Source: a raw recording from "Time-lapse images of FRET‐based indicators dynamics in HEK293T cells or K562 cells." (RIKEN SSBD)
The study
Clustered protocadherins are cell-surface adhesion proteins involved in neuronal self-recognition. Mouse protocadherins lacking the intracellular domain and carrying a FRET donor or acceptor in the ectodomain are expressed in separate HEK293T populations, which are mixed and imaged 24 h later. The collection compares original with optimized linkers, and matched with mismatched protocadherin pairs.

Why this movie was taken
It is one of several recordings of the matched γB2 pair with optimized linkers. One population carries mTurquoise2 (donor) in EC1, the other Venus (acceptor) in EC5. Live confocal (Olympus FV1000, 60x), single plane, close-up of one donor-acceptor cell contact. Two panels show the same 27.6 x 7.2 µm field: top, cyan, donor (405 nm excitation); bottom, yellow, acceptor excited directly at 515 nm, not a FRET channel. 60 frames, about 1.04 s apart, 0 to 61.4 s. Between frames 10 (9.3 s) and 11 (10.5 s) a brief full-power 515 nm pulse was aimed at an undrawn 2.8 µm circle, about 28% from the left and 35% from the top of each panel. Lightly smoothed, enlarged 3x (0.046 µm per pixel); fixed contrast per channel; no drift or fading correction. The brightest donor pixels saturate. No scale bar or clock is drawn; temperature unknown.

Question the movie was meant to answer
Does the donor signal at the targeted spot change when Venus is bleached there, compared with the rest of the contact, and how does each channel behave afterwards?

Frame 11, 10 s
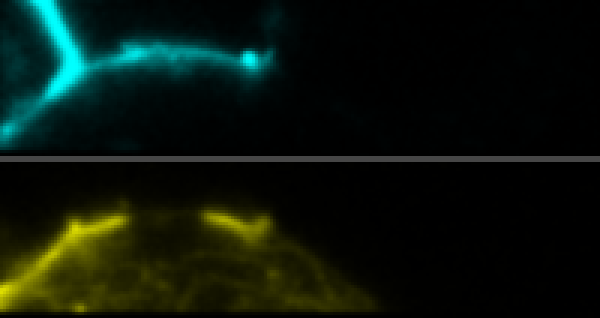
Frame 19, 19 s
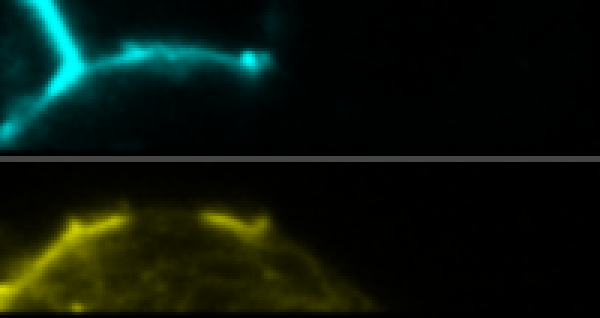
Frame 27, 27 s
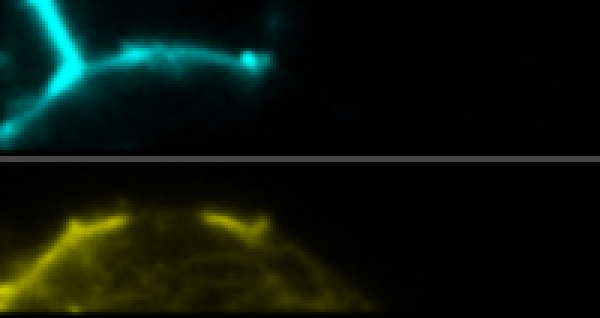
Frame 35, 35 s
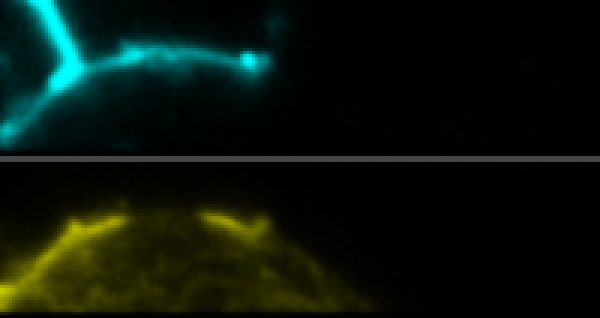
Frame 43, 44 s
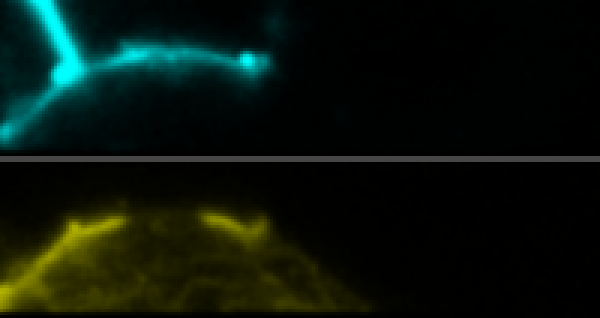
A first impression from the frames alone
Tail-less γB2 stays immobile at the contact for 51 s. Seen: the surviving Venus ends stay sharp and almost fixed beside the bare crest to the end of the movie, and no Venus line regrows from either flank. Known: a freely diffusing membrane protein would visibly blur or fill a gap of about 3.7 µm in this time. Inference: most surface γB2 has an effective diffusion below roughly 0.001 µm²/s. Without an intracellular domain, the ectodomains (trans binding, cis assembly or both) or crowding probably hold it, rather than tail anchoring. This bears on how protocadherin lattices could keep a contact stable long enough for self-recognition.

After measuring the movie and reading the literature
Most tail-less protocadherin stays put at contacts
When a stretch of fluorescent protocadherin-γB2 lacking its inner tail was bleached at a contact between two cells, most of the neighbouring protein did not spread into the gap over about 50 seconds in five of six contacts, while in the sixth it did move slowly; what holds it was not tested.

The cause of what follows is untested: no movie offered bleaches free membrane, a binding mutant, an inert membrane protein or full-length γB2.

Bleaching Venus on tail-less γB2 leaves a gap that stays open in all six contacts. In the main movie its edges do not widen: sigma goes 0.394 to 0.388 µm on the left and 0.361 to 0.311 µm on the right over about 47 s. Simulated diffusion of the same profile is recovered correctly at 0.001 µm²/s, and at 0.1 the gap would have filled to about half. A forward-diffusion fit gives 0.0000-0.0004, or 0.0000-0.0006 with summed rather than maximum intensity. Fade, drift, focus, saturation and repeated frames do not explain it. A minority may move: 9-12% at LI-cadherin's speed, 21-25% at 0.01 µm²/s.

Five of six contacts, with optimized and original linkers, have best-fit D at most about 0.001 µm²/s, though single estimates reach 0.0014-0.0018. The sixth, 190214_09, speaks against a general rule: its edges blur (0.45 to 0.80 µm on the left), D is 0.001-0.013, and its donor gain falls in the gap while flank donor rises. The same pulse and analysis can therefore show movement.

What holds the protein? Its own intracellular domain is deleted, so direct tail anchoring is out, although tailed partners from the host cell were not examined. Donor brightening shows trans proximity in the gap. LI-cadherin, without cytoplasmic binding, redistributes fully in HEK293 contacts at 0.124 µm²/s, and tail-less E-cadherin recovers like a non-binding mutant. Tail-less γB4 forms an ordered zigzag array at HEK293 contacts. An ectodomain network is the best explanation, at about 50%; trapping, overexpression and light damage remain open. The γB4 array needs a residue unique to γB4 among γ members. Because full-length γB4 shows no regular array, the stillness might even result from removing the tail, so the link to neuronal self-recognition is weak.

The source paper, PMC8593154, plots bleached-region Venus over time (Fig. 2d by its caption), and I found no discussion of mobility in its text. My searches found no FRAP of a clustered protocadherin at contacts, but cover only titles and abstracts of openly licensed papers. The nearest opened paper is PMC11830823, structural and on γB4; new here is a mobility estimate for γB2, in six contacts. The deciding test is the same bleach on free membrane and on cis- and trans-dead mutants.

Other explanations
1. Non-specific trapping (cortical fence, crowding, narrow cleft): about 25% as main cause. For: an E-cadherin mutant with no cis, trans or actin binding still has a 31% immobile fraction. Against: here the still share is about 65% or more even for a slow moving species, 88% or more for a fast one, in five contacts; LI-cadherin moves freely in HEK293 contacts.
2. Photodamage or light-induced cross-linking by the full-power pulse: about 10%. For: no low-dose control; a damaged zone could block entry. Against: one contact given the same pulse does exchange.
3. Overexpression aggregation or weak fluorescent-protein dimerisation: about 10%. Against: Venus is monomeric A206K, and FRET falls within a second of EGTA in K562 cells; neither measured mobility.
4. Refilling hidden by imaging bleaching: under 5%. Main flanks lose 23% after the pulse; corrected, and simulated diffusion would still be seen.
5. Low temperature alone: under 5%. Temperature is unknown; its effect is normally a few-fold (established knowledge).

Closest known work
Nearest: PMC11830823 (opened). Tail-less γB4 in HEK293 contacts forms an ordered zigzag array by electron tomography; full-length does not. Same: tail-less γ protocadherin, same kind of contact. Differs: static structure, other isoform; my word search found no FRAP or mobility text. Left as new: a mobility measurement of a tail-less clustered protocadherin at live contacts.
PMC3478510 (opened): FRAP of LI-cadherin at HEK293 contacts, D = 0.124 µm²/s, full redistribution. Similar assay and cells; opposite result. It cites E-cadherin as up to 90% immobile or about 0.0007 µm²/s, attributed to the cytoskeleton, so such slowness is itself known for a tailed cadherin.
PMC4728362 (opened, passages): E-cadherin FRAP; the tail-less mutant recovers as fast as a non-binding one, immobile fraction about 31-35%.
PMC8593154 (opened): source; plots the trace, found not to discuss mobility.
PMC8901172 (opened, passages): cis/trans chain model; no mobility data found.
PMC4660814 (opened, passage search): no FRAP or mobility text.

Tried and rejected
REJECTED: imaging fade hiding recovery; drift and focus, as donor line width stays within 5% and sideways shift is 0.15 µm or less in all six; duplicate frames; the maximum projection as cause, since summed and background-subtracted intensity gives 0-0.001 µm²/s in the same five contacts. The supplied movies are lightly smoothed, which widens edges equally in all frames; it cannot hide broadening with time. A single plane samples only one line of the contact.

MEASUREMENTS AGAINST MY READING: 190214_09 moves on both edges under both projections, with 81-84% moving at 0.01 µm²/s on its left edge; its line signal near the gap falls about as the far line does (0.72 versus 0.757), so it looks like redistribution rather than loss. In the other five, the mixture fit allows up to 35% moving at 0.01. Small positive values exist: other5 right 0.0014 +- 0.0002, other6 left 0.0017 +- 0.0003 by raw edge width, other3 left bootstrap up to 0.0018. Negative slopes at right edges (other2, other3) are not physical and reflect neighbouring structures or drift; they limit the edge-width method. Anything that moved before frame 11 is invisible beyond the 10-15% residual. The under-crest refill is only partial and may include blurred contact light, so it is a weak positive control.

